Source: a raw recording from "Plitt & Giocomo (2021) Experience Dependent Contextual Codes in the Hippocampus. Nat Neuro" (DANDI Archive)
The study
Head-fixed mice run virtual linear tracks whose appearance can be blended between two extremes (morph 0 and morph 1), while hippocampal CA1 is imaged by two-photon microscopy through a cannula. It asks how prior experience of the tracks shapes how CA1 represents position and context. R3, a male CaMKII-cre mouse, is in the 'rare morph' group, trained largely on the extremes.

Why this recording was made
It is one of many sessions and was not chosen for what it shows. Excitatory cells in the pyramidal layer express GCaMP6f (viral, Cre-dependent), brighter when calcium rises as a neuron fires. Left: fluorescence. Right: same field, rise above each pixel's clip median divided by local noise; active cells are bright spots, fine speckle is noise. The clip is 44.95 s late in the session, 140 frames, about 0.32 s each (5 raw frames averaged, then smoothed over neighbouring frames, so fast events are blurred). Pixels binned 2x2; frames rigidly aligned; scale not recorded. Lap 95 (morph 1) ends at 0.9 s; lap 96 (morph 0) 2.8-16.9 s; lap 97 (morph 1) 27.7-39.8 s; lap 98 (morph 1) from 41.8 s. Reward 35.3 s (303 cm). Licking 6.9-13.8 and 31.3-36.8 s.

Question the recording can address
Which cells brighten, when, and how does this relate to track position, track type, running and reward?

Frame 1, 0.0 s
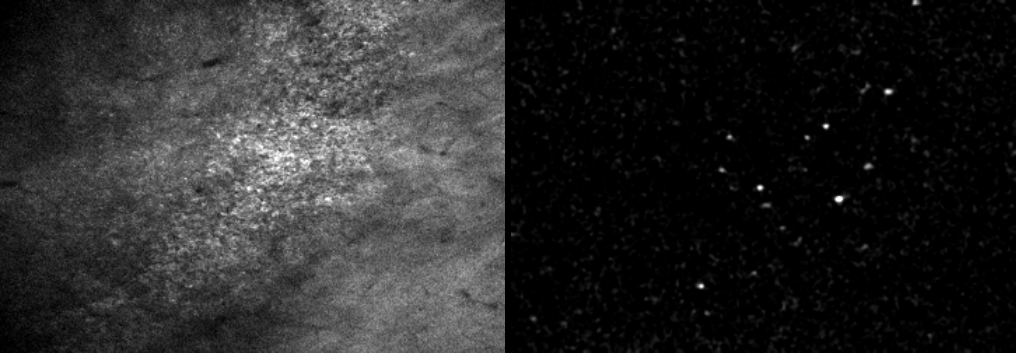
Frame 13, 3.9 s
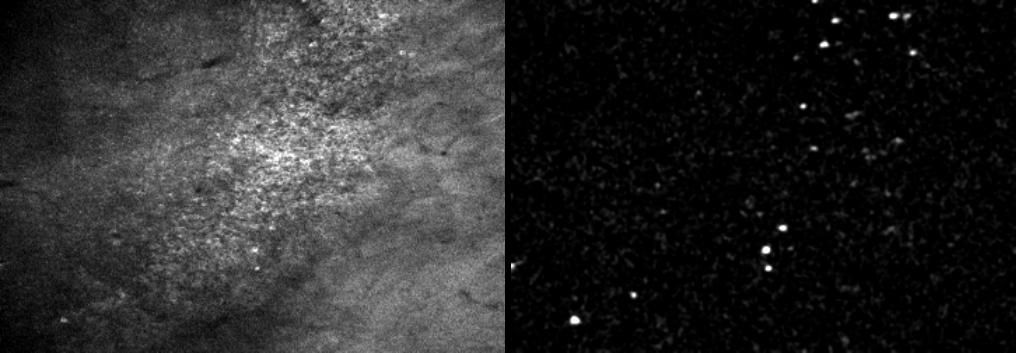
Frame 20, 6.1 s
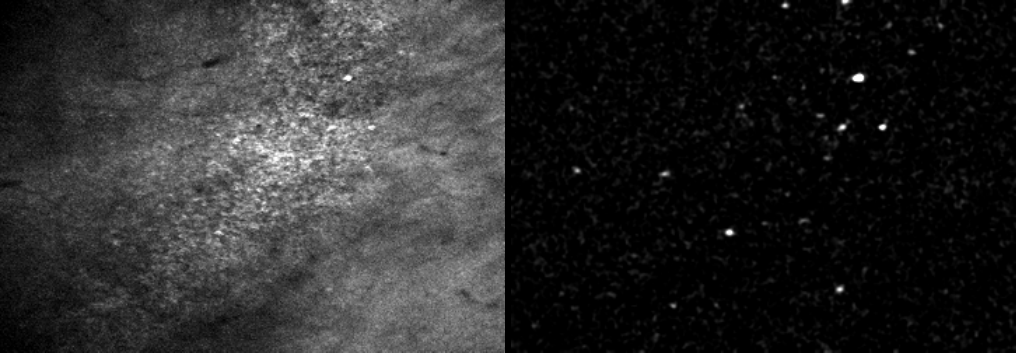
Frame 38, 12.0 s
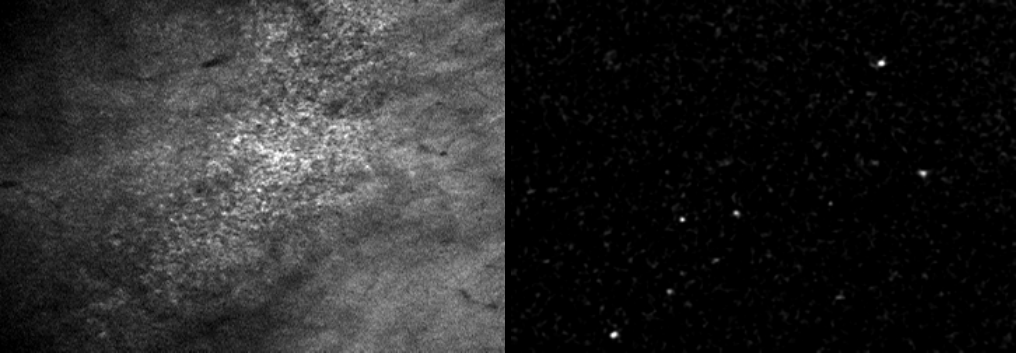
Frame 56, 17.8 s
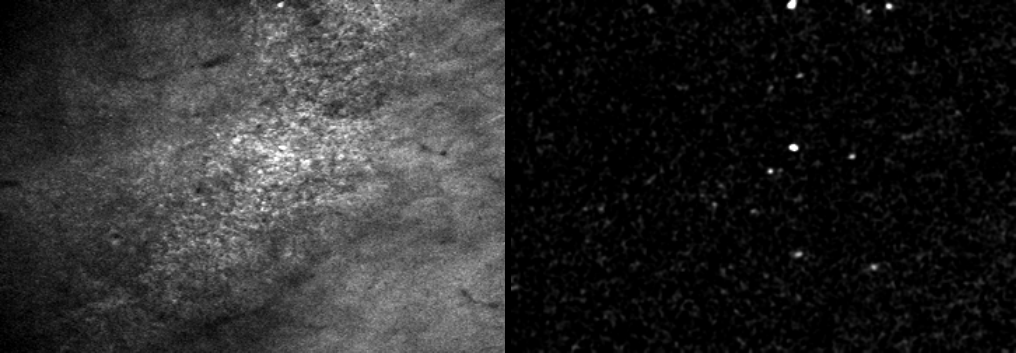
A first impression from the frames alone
A post-lap firing sequence recurs cell for cell after two morph 1 laps but not after the morph 0 lap. Seen: the central soma leading at 0.0-1.0 s and its left neighbour are active again at 39.8 s. The upper-end and upper-band pair of 2.3 s returns at 41.1 s, and the central soma of 2.3 s at 41.1-41.7 s. Measured in the notes: ensembles at matched delays after laps 95 and 97 correlate up to 0.8, against below 0.3 with the gap after lap 96. The track is absent and running is steady, so current track cues and speed do not explain the order. Inference: CA1 may carry a memory of which lap, or which outcome, just ended. Lap 96 was morph 0, had no logged reward and was followed by a 10.8 s gap, so track type, outcome and expected delay are confounded. Two repeats only.

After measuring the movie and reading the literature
Cells briefly signal which track just ended
Just after a virtual track ends, mouse hippocampal cells fire in a pattern that depends on which track it was: this held for the first 0.65 s in all five mice that could be tested, but out to 2 s only in the mouse of this recording.

First, what is missing. No movie has two gaps after morph 0, so it is unknown whether that sequence repeats. Each contrast rests on few laps, time cannot be separated from distance, and the screen content was not verifiable because the source paper could not be opened.

When a lap ends the mouse keeps running, with no track position until the next. In R3 the observation is confirmed. After the two morph 1 laps the same CA1 cells fire in the same order, up to 0.82 correlation, while neither gap resembles that after the morph 0 lap (at most 0.22). Thirteen cells are shared where 0.9 is expected, with matching peak order (rho 0.98); the morph 0 gap shares one with each. A sequence template finds nothing above 0.06 elsewhere in the clip. Focus, drift and brightness do not change.

Across mice the claim must be narrowed. Same-track gaps match better than different-track gaps in 5 of 5 mice at 0-0.65 s, 4 of 5 at 0.65-1.3 s (not R1), and only R3 at 1.3-2 s. R3 is the exception rather than the rule: different-track correlation rises to 0.54, 0.43, 0.35 and 0.54 in R2, R1, F3 and R4, though in F3 on one shared cell. In R2 this happens early in a 10.8 s gap, so it is timed from lap end.

Processing could contribute. Averaging five raw frames, smoothing and calcium decay leak lap-end firing into the first 0.65 s. Excluding cells active around either lap end, the 0.65-1.3 s difference survives in R3, R2 and R4, is small in R1 and vanishes in F3. Choosing this excerpt cannot make gaps match, but it limits the number of laps.

The first reader left track and outcome confounded, rightly for this movie. R1 and F3 had rewarded laps of both tracks and still differ at 0-0.65 s, so reward is not required there; later their support is weak. Outcome might still explain R3's long separation. The next track is not needed: in R3 and F3 matching gaps precede different tracks.

Seen: a brief after-pattern specific to the track just run. Untested: memory, cause, use in behaviour. Each track's map running past its edge is a plain account (about 45%). The nearest opened paper describes reward-relative sequences entering the teleport period, and odour-delay work shows cue-specific sequences outlasting a cue. The comparison by previous track was not found in passages read, so I call it a new case of a known kind.

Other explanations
1. Place fields of each track's map spilling past its edge with distance run. Fits everything; time and distance not separable here. About 45%, and largely compatible with the explanation above.
2. Carry-over from end-of-track firing through calcium decay, 5-frame averaging and 1-2-1 smoothing. Could produce much of the 0-0.65 s effect in all 5 mice, since frames there still contain lap-end signal. Not sufficient in R3, R2, R4, where cells silent around lap end still differ by track at 0.65-1.3 s; sufficient for F3 and possibly R1. Late-starting cells favour the same track in R3 (5 of 7 vs 0 of 7) and weakly in R2 (10 vs 5 of 15) and R1 (7 vs 4 of 15); in R4 different-track reuse is high too (6-7 of 10), and F3 has 0-1 such cells. About 20% as the whole cause outside R3.
3. Outcome or expected delay. Fully confounded in R3 and R2. Not required early (R1, F3). It could still explain why R3 alone stays separate to 2 s, although R2's unrewarded lap does converge: about 25% for that part. F5, opposite outcomes on the same morph, matches at 0.42 (null maximum 0.18) but has few cells and blocky activity.
4. Speed or motor difference: R3 slower after lap 96. In R1 speeds overlap. About 10%.
5. A residual visual cue in the gap: unverified, about 10%.
6. Focus, drift, brightness: rejected.

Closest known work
Nearest opened: PMC12229899 (Sosa, Plitt, Giocomo 2025; passages). Same lab, 450 cm VR track, CA1 two-photon; examines the grey teleport period, reports reward-relative sequences extending sparsely into it and track-relative density highest at track ends. Left as new: comparison of gap patterns by which of two interleaved tracks just ended, not found in the passages read.
PMC12588557 (Dorian 2025; passages): CA1 sequences specific to the preceding odour tile a 2.5-5 s delay. Same: cue-specific sequence outlasting the cue. Differs: working-memory task with odours.
PMC12411278 (voltage imaging 2025; passages): describes odour-specific time cells encoding the preceding cue through a delay. Same differences.
PMC8185092 (search abstract only): place sequences on correct and error trials.
From memory, not opened: memory-specific delay sequences in rats; retrospective coding on shared maze arms.

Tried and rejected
- Outcome as the sole cause early in the gap: rejected by R1 and F3.
- Next-track coding: rejected by lap order in R3 and F3.
- Decay or smoothing as the whole cause: rejected in R3, R2, R4; not rejected in F3, unclear in R1.
- 'Track-specific for the whole gap' as a general rule: holds in 1 of 5.
- Focus, drift, brightness, repeated frames: none found.
- The all-pairs null in a check was undefined for R3, R1, F3 and others in part (frames without events); the template null of a check replaced it.
- A strict peak criterion (Z above 15) left 3 cells and was dropped.
- My earlier title said 'replay'; withdrawn, nothing here tests replay.

